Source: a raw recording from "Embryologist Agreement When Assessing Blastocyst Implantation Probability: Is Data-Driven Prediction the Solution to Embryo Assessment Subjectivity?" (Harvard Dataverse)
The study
The deposit's spreadsheets show that embryologists and a model graded these videos for implantation probability, and that three embryologists also gave morphology scores. There are no treatment or control groups. This embryo's grades and outcome are not given in its caption.

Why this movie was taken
It is one recording of the collection, made as material for embryo assessment and not chosen for any particular event; it may be uneventful. It shows one living human IVF embryo in a round microwell of a time-lapse incubator (EmbryoScope-type, inferred). Grey is label-free transmitted light at one focal plane, with no fluorescent marker; the large ring is the well wall. There are 471 frames, about 15.1 min apart (slightly uneven), from 0.8 to 119.0 h on the instrument's clock; frame 100 = 26.0 h, 200 = 51.0 h, 300 = 76.0 h, 400 = 101.1 h. Clock zero is inferred to be insemination. Insemination method, culture conditions and pixel size are unknown; no stimulus is recorded. The compressed source was shrunk to 360 px, its corner labels blanked, one fixed contrast applied, without registration. Abrupt whole-field changes of position, focus or brightness are probably from the instrument or dish handling.

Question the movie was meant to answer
How does this embryo's appearance change over the recording, and when does each visible change occur?

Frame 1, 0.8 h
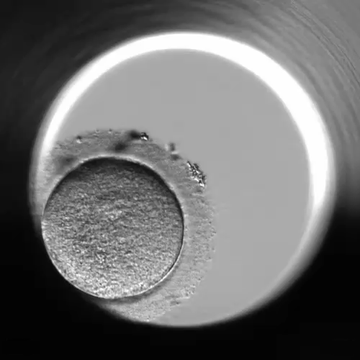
The system is a single human egg, presumably just inseminated, inside its zona pellucida, the glycoprotein coat that lets sperm bind and later holds the cleaving cells together. In human eggs generally, sperm PLCζ triggers calcium oscillations. These release cortical granules, which harden the zona, and complete meiosis II, expelling a second polar body within a few hours. Two pronuclei then form, move together and break down before first cleavage at roughly a day. Stored maternal RNA and protein drive the early divisions, the embryo's genome takes over around the four- to eight-cell stage, and compaction and a fluid-filled blastocyst follow by days four to five. The recording tests whether, and when, this embryo passes each step.

At 0.8 h the egg is one undivided, round cell whose finely granular cytoplasm, packed with organelles, nearly fills the zona, leaving little perivitelline space. No pronucleus is visible, as expected this early, and I cannot identify a polar body in this plane, so meiotic stage and fertilisation remain unproven. The zona carries only a few dark or refractile clumps, probably leftover cumulus–corona cells. Such thorough stripping so soon would fit sperm injection, but that is a guess.

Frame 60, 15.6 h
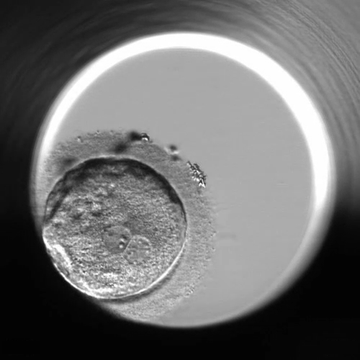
The egg has been activated and is now a zygote with two pronuclei, which is good evidence of normal fertilisation: presumably one maternal and one paternal genome, each rewrapped in a nuclear envelope. Faint nuclear outlines emerge by about 10.6 h. By 13.1 h two similar-sized pronuclei lie pressed together, and by 15.6 h the pair has turned obliquely, with sharper envelopes. In other human zygotes, microtubules and dynein bring pronuclei together, and DNA replication occurs during this stage; neither is visible here.

Small nucleolar precursor bodies now show inside the pronuclei. Two prominent ones sit at the shared border in one pronucleus, while those in the other look fainter and more scattered. Such clustering usually tracks chromatin gathering toward the interface before mitosis.

From about 9 h the cell margin turns uneven and a clear, flattened patch opens beneath the cortex on the well-wall side, then persists. This fits the cytoplasmic halo of other human zygotes, a microtubule-organised withdrawal of granules toward the cell centre (PMC8620661); the microtubules cannot be seen here. From about 14 h a cluster of small refractile bodies also appears between the pronuclei and the upper zona. These could be cytoplasmic vesicles or out-of-plane polar-body fragments, so I still cannot identify an intact polar body, and meiotic completion is inferred from the pronuclei.

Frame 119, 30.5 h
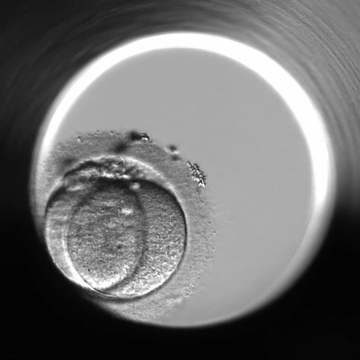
The zygote has entered and completed its first mitosis, turning one cell into two blastomeres. The pronuclei stay pressed together, with nucleolar precursors near their border, until 23.4 h. One has lost its outline by 23.7 h and the other by 23.9 h, so their envelopes probably broke down almost together. In other cells, CDK1–cyclin B drives that breakdown, releasing chromosomes to the spindle; neither is visible here.

Over the same half hour the cell rounds up, its coarse cytoplasm evens out and the clear cortical patch closes, probably through cortical tension and organelle redispersal. The patch has lasted about 14 h, close to the average halo in other human zygotes (PMC8620661).

Cytokinesis follows about two hours later. The cell surface flattens at 26.0 h, the cleft cuts in by 26.2 h, and two overlapping blastomeres stand out by 26.5 h; the lens between them is overlap rather than a third cell. As they pull away from the upper zona, irregular, granular material fills the space. The brightest of the refractile bodies that lay over the zygote before division can be followed into it, so some of this material predates cleavage; the rest is probably cytoplasmic fragments shed during it, perhaps with polar bodies. From 28.0 to 30.5 h the overlap narrows slightly as the cells settle, with no further division and no clear nuclei.

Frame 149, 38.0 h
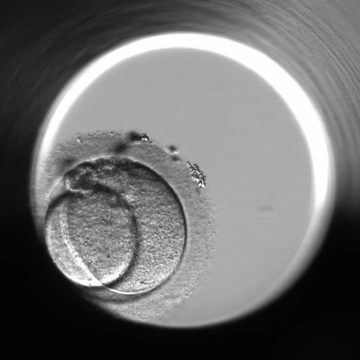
The embryo stays at the two-cell stage, with both blastomeres probably passing through DNA replication and G2 out of sight, and then begins to rearrange, possibly as it nears its second round of mitosis. Through 35.5 h the cells barely move and only pale cytoplasmic patches in the overlap shift about; no nucleus can be identified.

Between 35.5 and 38.0 h the blastomere with the coarser-looking exposed cytoplasm slides and rounds up into the fragment-filled space, until it presses against the zona. Its partner settles the opposite way, and the fragments are squeezed into the notch between them. The zona and its attached debris stay put, so the cells are moving inside it.

The cytoplasm also looks more even by 38.0 h, as it did before first cleavage. Cortical stiffening at mitotic entry could explain this, and roughly 10–12 h after first cleavage is typical timing in other human embryos. Simple sliding or rotation of the pair remains possible, since neither cell shows a furrow.

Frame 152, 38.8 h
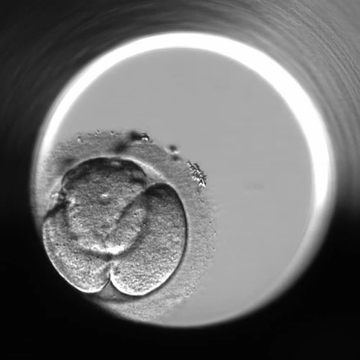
The embryo has entered its second round of cleavage, and at least one blastomere has divided, giving three recognisable cells by 38.8 h. This supports mitotic entry over simple sliding as the reason for the earlier rearrangement.

By 38.3 h a curved boundary with a sharp, forked end has appeared within the overlap, probably a cleavage furrow biting into the blastomere that had moved toward the fragments. By 38.5 h its likely daughters bulge apart and a deep cleft separates the cells at the margin; by 38.8 h three rounded outlines overlap, one nested above the other two. The overlap leaves the parentage uncertain and could hide a fourth cell. In other dividing cells, RhoA-driven actomyosin rings constrict this quickly, though the abscission that finally separates daughters can lag.

If the other blastomere is still undivided, the two are out of step, which is common in human embryos. The fragments are pushed against the zona and into the notches as the cells repack.

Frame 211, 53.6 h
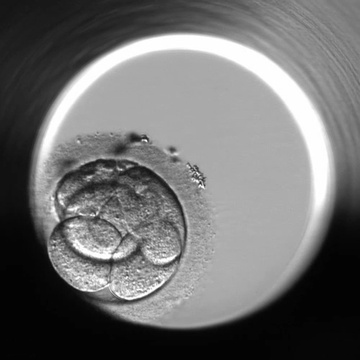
The embryo pauses between divisions for about 11.5 h, then enters a third round of cleavage. From 38.8 to 50.2 h the same three outlines persist. They shift most before about 40 h, as the cells relax and flatten against one another after division, and then only settle. The cells are presumably copying DNA and preparing for mitosis, though no nuclei can be identified. This long pause could mean one blastomere lagged, but a fourth cell hidden beneath the others remains equally plausible.

Between 50.2 and 50.5 h the large blastomere beside the open perivitelline space divides. One likely daughter fills that space, while the other stays low, beside the cleft; the lens between them is probably overlap. At about 52.2–52.7 h a new notch and further boundaries cross the upper mass beside the fragments, so the upper blastomere has probably divided about two hours later, giving at least five cells by 53.6 h, perhaps six or more.

The new cells flatten the fragments against the zona. Without clear growth of the whole embryo, each division partitions existing cytoplasm into smaller cells. In other human embryos low-level transcription already begins in the zygote (PMC8826644), and the main wave of genome activation comes at about this stage; neither can be seen here.

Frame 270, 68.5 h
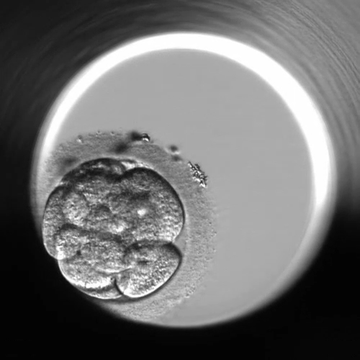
The embryo finishes its third cleavage round, pauses for several hours as a group of roughly eight cells, then divides again. The last large blastomere on the well-wall side divides abruptly between 54.4 and 54.6 h, when several smaller rounded profiles replace it. Its neighbours repack until about 55.5 h, and overlap prevents an exact count. This round has therefore taken about four hours, with its divisions clearly out of step.

From 56.1 to 63.4 h the arrangement barely changes apart from small shifts at contacts, which fits an interphase in which the cells copy DNA and, in other human embryos, rely increasingly on their own genome.

A fourth round begins at about 65 h. Between 64.7 and 65.2 h the lower blastomere facing the open well suddenly narrows, a notch opens beside it and new rounded profiles appear next to it, so it has probably divided. The large blastomere above it has meanwhile pulled away from the zona and turned angular, with a fine point reaching toward the zona at about 66 h, and it rounds out again by 68.5 h without a visible furrow. Actomyosin contraction as it prepares to divide probably explains this.

Interior boundaries are also fainter by 68.5 h, possibly from early E-cadherin adhesion or simply more overlapping cells. Deep outer clefts show that compaction is not established, and fragments remain capped beneath the zona.

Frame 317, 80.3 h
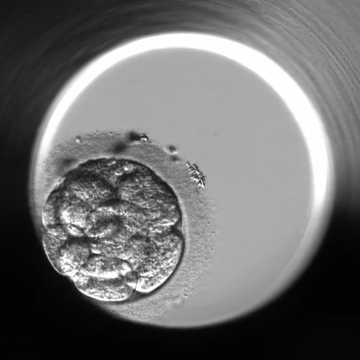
The embryo continues its fourth cleavage round in separate bursts, dividing its cytoplasm among perhaps a dozen or more cells without clear overall growth. Between 68.5 and 69.5 h smaller profiles replace the large upper blastomere that had turned angular, and by 70.5 h new boundaries cross the lower cell beside it. This supports mitosis as the cause of that earlier shape change.

From 70.5 to 76.2 h the cells mainly settle and flatten against their neighbours, partly filling the outer clefts, while some contacts blur and then sharpen. At about 77.3–77.5 h a new cleft splits the blastomere on the side nearest the well wall into two lobes, and by about 79.3 h the lower blastomere next to them has separated into two layers, probably by another division. By 80.3 h rounded cells stand out in the upper mass, so the divisions remain out of step.

The fainter boundaries at 68.5 h were probably overlap or mitotic rearrangement rather than lasting adhesion, since they sharpened again. In the lower cells facing the open well, a boundary fades after 76.2 h, possibly through local E-cadherin-based flattening or a focus change, but rounded, separate cells elsewhere show that compaction is still incomplete.

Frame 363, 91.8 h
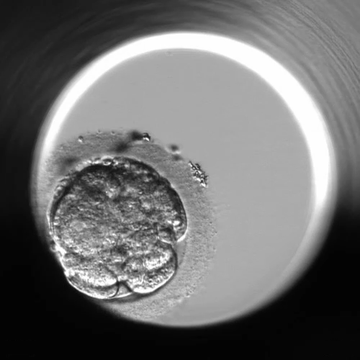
The embryo now compacts, changing from a cluster of separate blastomeres into a morula. From 80.3 to 84.0 h the cells remain rounded, with deep clefts around a cell overlying the centre. Boundaries between them begin to blur on the side nearest the well wall by 86.1–88.1 h. By 91.8 h much of the embryo is one smooth-edged mass, drawn away from the upper zona, with small granular bodies left in the gap. These are probably excluded fragments.

In other mammalian embryos, E-cadherin holds contacts together while cortical actomyosin tension draws cells inward; human embryos appear to rely strongly on that contractility.

The cells facing the open well lag. Several smaller profiles appear there by 89.8 h, probably through further division, and mitotic rounding could delay their flattening. Two lobes and a deep notch persist, so compaction is incomplete. That region's boundary fading after 76.2 h was therefore not lasting adhesion, since its clefts returned. No blastocoel is visible.

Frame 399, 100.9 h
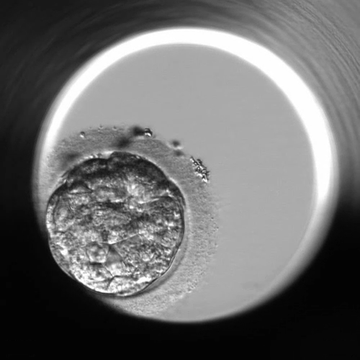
The embryo completes most of its compaction and then begins to change internally, perhaps at the start of cavitation. The lagging lower lobes join the mass between 91.8 and 94.9 h as their notches close. The cells meanwhile draw away from the zona nearest the well wall, leaving excluded fragments in the gap. One cell on that side still resists: it bulges as a rounded lobe at about 94.1–95.6 h, perhaps in mitosis, then flattens back into the mass by 96.6 h. By 96.6–97.9 h the embryo is a morula with a nearly continuous edge and few readable cell boundaries, consistent with strong adhesion and cortical tension. Its contents shift abruptly at about 97.4 h while the zona stays put, so the whole mass probably turned inside it.

From 97.9 h the mass rounds out and refills most of the gap. Small round profiles appear inside by 99.4 h, and by 100.9 h sharp lines and pale angular patches separate cells. These could be the first fluid pockets: in other mammalian embryos, outer cells seal with tight junctions and Na⁺/K⁺-ATPase draws water inward. Vacuoles or partial loosening of contacts could look similar, and no single blastocoel exists yet. Shallow lobes persist at the upper surface, so some cells there may be incompletely integrated or dividing.

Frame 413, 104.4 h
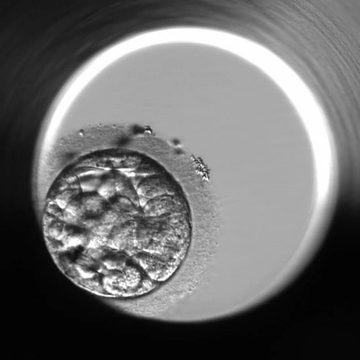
The embryo is probably cavitating: cells that had packed into a morula are being separated by fluid accumulating between them, making this an early blastocyst. The pale gap between lower cells at 100.9 h deepens by 102.2 h, and smooth-edged spaces spread through the upper half by 103.2 h. The debris on the zona stays sharp throughout, so this is not a focus shift, although vacuoles could still contribute.

The lobed upper surface rounds out by 102.7 h, and by 104.4 h the embryo is about 6–7% wider and presses against the zona. In mammalian embryos, sealed outer cells pump Na⁺ inward and water follows, while small pockets merge into one lumen. A large lens-shaped profile against the upper open-well zona, first clear at about 101.4 h, is as granular as the cells around it, so it is probably a stretched outer cell rather than fluid. From 103.7 h smaller rounded profiles replace it, through division or rearrangement. Thin boundaries under the upper surface by 104.4 h suggest flattening trophectoderm.

No dominant cavity or definite inner cell mass is identifiable. A rounded granular cell appears at the lower edge at 104.4 h and may be entering mitosis or poorly integrated.

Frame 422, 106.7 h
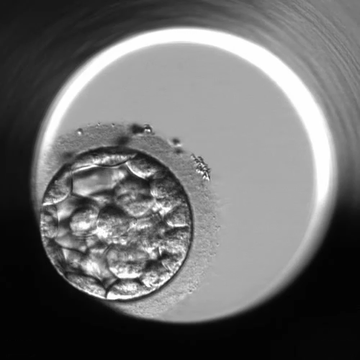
The embryo is now clearly cavitating, with fluid separating a flattened outer layer from rounder cells inside, the first visible sign of trophectoderm taking shape. The sharpest rearrangement is over by 104.9 h. The zona and its debris stay still and sharp meanwhile, so the mass itself probably turned or its inner contacts gave way. A clear-walled compartment under the upper cells then persists and deepens through 106.7 h. Its interior is smooth, unlike the granular cells around it, making fluid likely, though a large vacuole remains possible. Other angular pockets open toward the well wall and change shape, but they have not merged into one dominant lumen.

The embryo widens only about another 3%, so fluid is largely reshaping internal space. Along the zona, outer cells become shallow domes meeting at narrow wedges, consistent with tight-junction sealing and stretching by luminal pressure. The granular cell at the lower edge now lies inside such cells, probably because they spread around it or it moved inward.

By 106.4 h several rounded cells stand out centrally. They could contribute to the inner cell mass, but have not gathered into a compact cluster.

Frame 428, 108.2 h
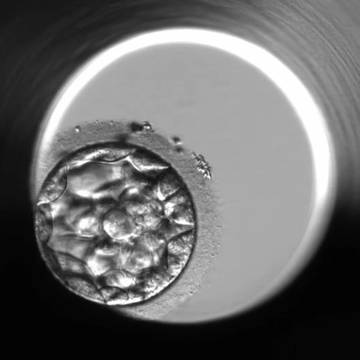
The blastocyst starts expanding in earnest: it widens by about 6–7% in 1.5 h, roughly a fifth more volume if it is near-spherical, and the zona thins slightly as its inner face moves outward. Fluid is therefore now stretching the whole embryo as well as reshaping its interior. Continued Na⁺-driven water entry behind a sealed trophectoderm would explain this, although ion transport and junctions cannot be seen.

The inner cells rearrange fastest before about 107.2 h, when the large rounded cell in the lower half loses its outline; it may have divided, moved or left the focal plane. A small domed cell also appears at the lower edge by 106.9 h and then flattens, perhaps after mitotic rounding.

Afterward the outer cells bow inward between sharper wedges, and pale spaces toward the well wall look more continuous, probably as pockets join. A rounded central cell stands out beside tiny granular bodies, possibly trapped fragments. Cells still cross the cavity, with no compact inner cell mass.

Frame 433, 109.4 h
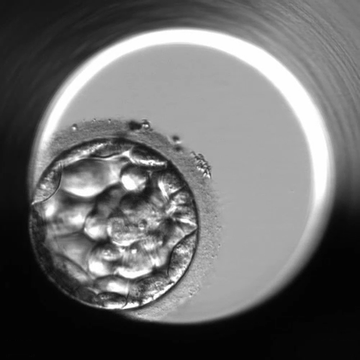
The blastocyst keeps expanding, widening by another 4–5% in about 1.2 h, as fluid opens space toward the well wall and inner cells begin to stand apart as a mass on the open-well side. Outer cells along the lower well-wall side lose their domed profiles and thin by 109.4 h, as expected if luminal pressure is stretching the trophectoderm.

The sharpest rearrangement comes between 108.7 and 108.9 h: a dark strand beneath the upper compartment disappears and a smooth, round, bright-centred body appears beside it, then persists. A stretched cell may have lost a contact and rounded up under cortical tension, but a fluid-filled bulge could look similar.

By 109.2 h the inner cells show rounded borders against the cavity, suggesting that widening fluid spaces are separating them from the outer layer. The central cell's outline softens by 109.4 h, with the small granular body still beside it. Thin partitions still cross the cavity, so this grouping may become the inner cell mass but is not yet compact.

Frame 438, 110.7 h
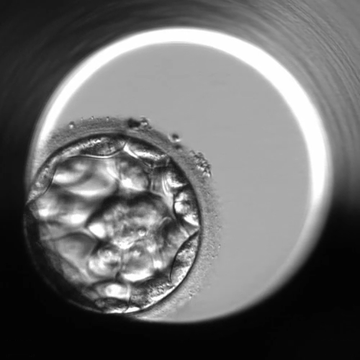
The blastocyst keeps expanding at a similar pace, widening about 5% in 1.3 h, while its inner cells draw together into a more coherent mass. The central cell and its neighbours still show separate outlines at 109.7 h. From 109.9 to 110.4 h those borders blur and the upper edges join into one continuous arch facing the cavity. Adhesion and contractility probably drive this, as in a forming inner cell mass, though overlap or a small focus change could also soften the borders.

Fluid also opens spaces between this mass and the outer cells on the open-well side by 110.4 h, so the mass now looks more central, held by thin strands. The domed trophectoderm near the upper well wall flattens and the zona thins further, as expected under luminal pressure.

The bright-centred body broadens and loses its smooth outline after 109.9 h, showing that its rounding was temporary; whether it is a cell or a fluid-filled bulge remains unclear. Partitions still divide the cavity.

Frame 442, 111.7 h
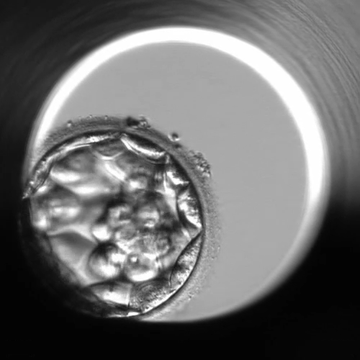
The blastocyst keeps expanding, widening another 4% or so in an hour, but its inner cells stand apart again instead of tightening into one mass. The continuous arch facing the upper cavity gains a notch by 111.0 h, becomes two domes by 111.2–111.5 h, and breaks into several rounded outlines by 111.7 h. The smooth arch at 110.7 h was therefore not lasting consolidation. Cells may be rounding for division or rearranging their contacts, although expansion could also have shifted the focal section. The group stays together, so it may still form the inner cell mass.

The trophectoderm changes fastest beneath the upper zona. A broad, granular cell bulging inward at 110.7 h gives way by 111.0 h to a smaller lens, then to a thin layer with a faint arc below. Stretching under luminal pressure probably explains this, though division or sliding out of plane is possible. Partitions toward the well wall persist, so fluid pressure has not yet visibly cleared one open cavity.

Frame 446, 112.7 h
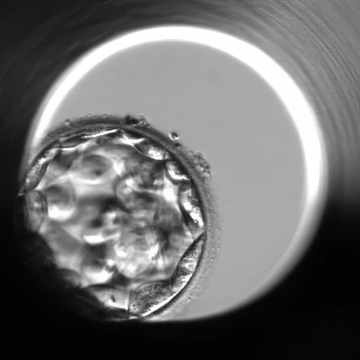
The blastocyst keeps opening its cavity, but it widens only about 2–3% in this hour, so much of the change is cells rearranging around the fluid. Toward the well wall, a long partition fades between 112.2 and 112.5 h. The oblique strand beneath the upper zona persists until 112.5 h and is then lost or remodelled by 112.7 h. Luminal pressure may be breaking or stretching these last contacts so that pockets join. The whole field also shifts slightly at 112.5 h, however, so they could simply have left the focal plane.

A cell beside the well wall rounds up by 112.2 h and stays round, next to a second profile by 112.5 h. Mitotic rounding or division is possible, but no furrow is visible. The long trophectoderm cell at the upper open-well side shortens in section to a granular lens by 112.5 h, probably as its neighbours slide or stretch.

The lower inner cells, separate domes at 111.7 h, blur into a broad, mottled group by 112.7 h. Because such borders have already blurred and returned, this is not yet proof of a compact inner cell mass.

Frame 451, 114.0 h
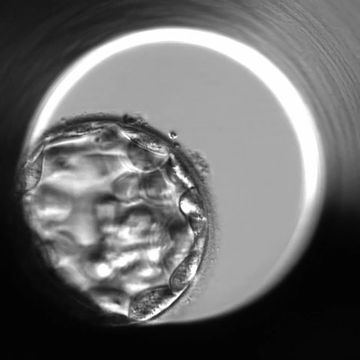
The blastocyst's expansion slows to roughly 1–2% in this 1.3 h, while its cells keep rearranging around the fluid. The round profile in the upper cavity fades by 113.0 h, leaving a broader pale space that probably reflects joined pockets, though the cell could have left the focal plane.

Two inner groups now separate. A smooth-edged profile sharpens above the mottled mass by 113.0 h, and a boundary divides it into two adjoining lobes by 113.5–114.0 h. A division is possible, but two overlapping cells moving apart is equally plausible. Below it, the larger group gains an arched upper edge without becoming clearly compact.

The trophectoderm remodels cell by cell: a dome emerges beneath the granular upper lens by 113.2 h and persists, the lower open-well lens shortens by 113.5 h, and another cell bulges inward by 114.0 h. Contractility or mitotic rounding may locally oppose luminal stretching. The rounded cell near the well wall shows no furrow, weakening the earlier mitosis suggestion.

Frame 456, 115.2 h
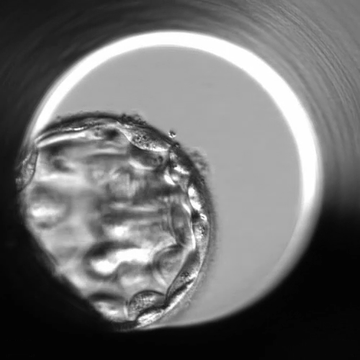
The blastocyst is expanding a little faster again, widening roughly 3% in 1.2 h, while its outer and inner cells slide past one another around the fluid. Luminal pressure is probably stretching the trophectoderm: the cell bulging inward on the open-well side flattens by 114.5 h, and the lens below it becomes long and thin by 115.2 h. Local rounding still opposes this, as the granular cell at the lower edge shortens into a dome over a thin outer layer, which may be a neighbour spreading beneath it.

Two smooth profiles emerge just inside the open-well trophectoderm by 114.7 h and persist. They could be inner cells displaced outward, or outer cells coming into the focal plane.

The inner group loses its arched edge by about 115.0 h. Between 115.0 and 115.2 h the interior then moves abruptly while the debris on the zona barely shifts, so the blastocyst probably turned or settled inside its coat. The two upper lobes blur into mottled texture in that same step, which may only show them in a new section, so neither division nor a lost contact is supported. A compact inner cell mass remains unproven.

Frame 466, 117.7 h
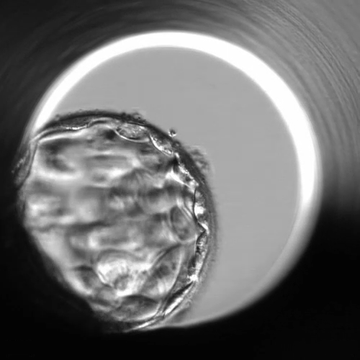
The blastocyst nearly holds its size, widening only about 1–2% in 2.5 h, while its outer layer is remodelled into thinner, more numerous segments. Beneath the upper zona, the single long granular cell gives way by 115.7 h to two lenses meeting at a notch, and both persist. Trophectoderm division would explain this, but no furrow is visible and a neighbour may have moved into plane.

The granular dome at the lower edge flattens from 116.0 h into a long lens, so its earlier rounding was temporary; the outer cell at the upper well wall thins too. Luminal pressure is probably still stretching the trophectoderm, perhaps balanced by fluid leakage or zona resistance.

Of the two smooth profiles on the open-well side, the lower broadens after 116.5 h and lies obliquely along the outer layer by 117.7 h, making a spreading trophectoderm cell likelier than a displaced inner cell. Inner outlines keep shifting: a rounded profile near the well wall at 116.5–117.0 h fades, and the lower group gains another arch only by 117.7 h, so a compact inner cell mass remains unproven.

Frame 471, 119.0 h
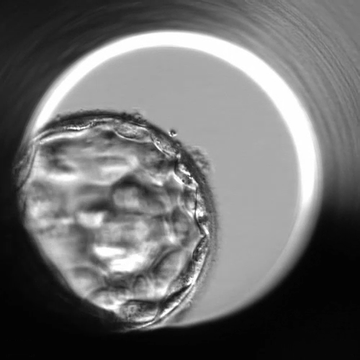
The blastocyst ends the recording expanded but still inside its zona, with no visible hatching. Its size barely changes over this 1.3 h, so fluid entry is probably balanced by leakage or zona resistance while its cells keep moving.

The lower inner group loses its arch between 118.0 and 118.2 h, in the same step as a shift of the whole field, so a change of section could explain this as well as separating cells. From 118.5 h a row of small, scalloped profiles lies beneath it, along the outer layer; these may be trophectoderm cells seen obliquely or inner cells rearranging. The long boundary running toward the well wall also breaks up by 118.5 h, possibly as another contact yields to fluid, though the same shift could hide it. Nearer the centre, a rounded profile gradually sharpens by 119.0 h, without a furrow.

At the lower edge, the granular lens shortens into a dome again by 119.0 h, so its flattening was temporary too. Trophectoderm and cavity are well supported, but a compact inner cell mass remains unproven in this plane.

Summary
A fertilised human egg first partitions stored cytoplasm into smaller cells, then uses adhesion, contractility and fluid transport to build a blastocyst. This one formed two pronuclei (clear by 13.1 h, gone by 23.9 h) and divided between 26.0 and 26.5 h, with fragments then visible beneath the zona. A second cleavage round began near 38.3 h, a third ran in steps from 50.2 to about 55 h, and a fourth from about 65 to 80 h; none of the later rounds was synchronised. From 86 h the cells compacted into a morula, nearly complete by 96–98 h, leaving excluded bodies outside.

Pale gaps from 100.9 h became a convincing cavity by 106.7 h. Expansion was fastest between about 106.7 and 111.7 h (roughly 4% in diameter per hour), then slowed, with trophectoderm flattening and the zona thinning. Tight junctions, Na⁺ pumping and E-cadherin adhesion are known from mammalian embryos generally, not shown here. At 119.0 h the blastocyst was expanded and unhatched, without a provable compact inner cell mass.

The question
The movie answers this partly. It clearly shows one cell becoming a pronuclear zygote (13.1–23.4 h), two cells (by 26.5 h), a morula (about 96.6–97.9 h) and an expanding blastocyst (106.7–119.0 h). The single cell at 0.8 h, separate blastomeres at 53.6 h, fluid spaces at 104.4 h, and thin outer cells at 111.7 and 119.0 h show the overall course. Individual divisions can be timed at about 50.4, 54.5, 65, 69 and 77.4 h, but overlap prevents exact cell counts and four-cell timing, and one focal plane leaves cavitation onset uncertain within about 100–105 h. As the blastocyst expands, the debris on its zona drifts out of focus, so late inner outlines partly reflect a changing section. No intact polar body, completed inner cell mass formation or hatching was seen. Appearance alone cannot establish implantation potential.

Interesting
1. Inner cells repeatedly form arches and separate again (about 110–118 h). Adhesion may be provisional before an inner cell mass consolidates, but some late changes (115.2 and 118.2 h) coincide with abrupt shifts of the contents or the whole field; moderate confidence that the earlier outlines change, low that contacts do. Focal-stack imaging with membrane, NANOG and GATA3 labelling could separate remodelling from section shifts and identify lineages.

2. The granular outer cell at the lower edge domes, flattens and domes again (115.2–119.0 h) while its neighbours thin. It may be locally contractile, poorly stretched or intermittently rounding without division; moderate confidence in the shape change, low in its cause. Live actomyosin and chromatin imaging, or laser ablation of its cortex, would test this.

3. The zona thins to about a third of its early thickness on the open-well side, while its outer rim moves less than its inner face. Stretching a shell of constant volume by this much should leave nearly 60%, so compression, loss of outer material or softening probably contributes too; high confidence in thinning, low in mechanism. Thinning by about half between blastulation and biopsy is usual in other human embryos (PMC11595650). Three-dimensional zona volume measurements, stiffness probing and protease inhibition could distinguish these.

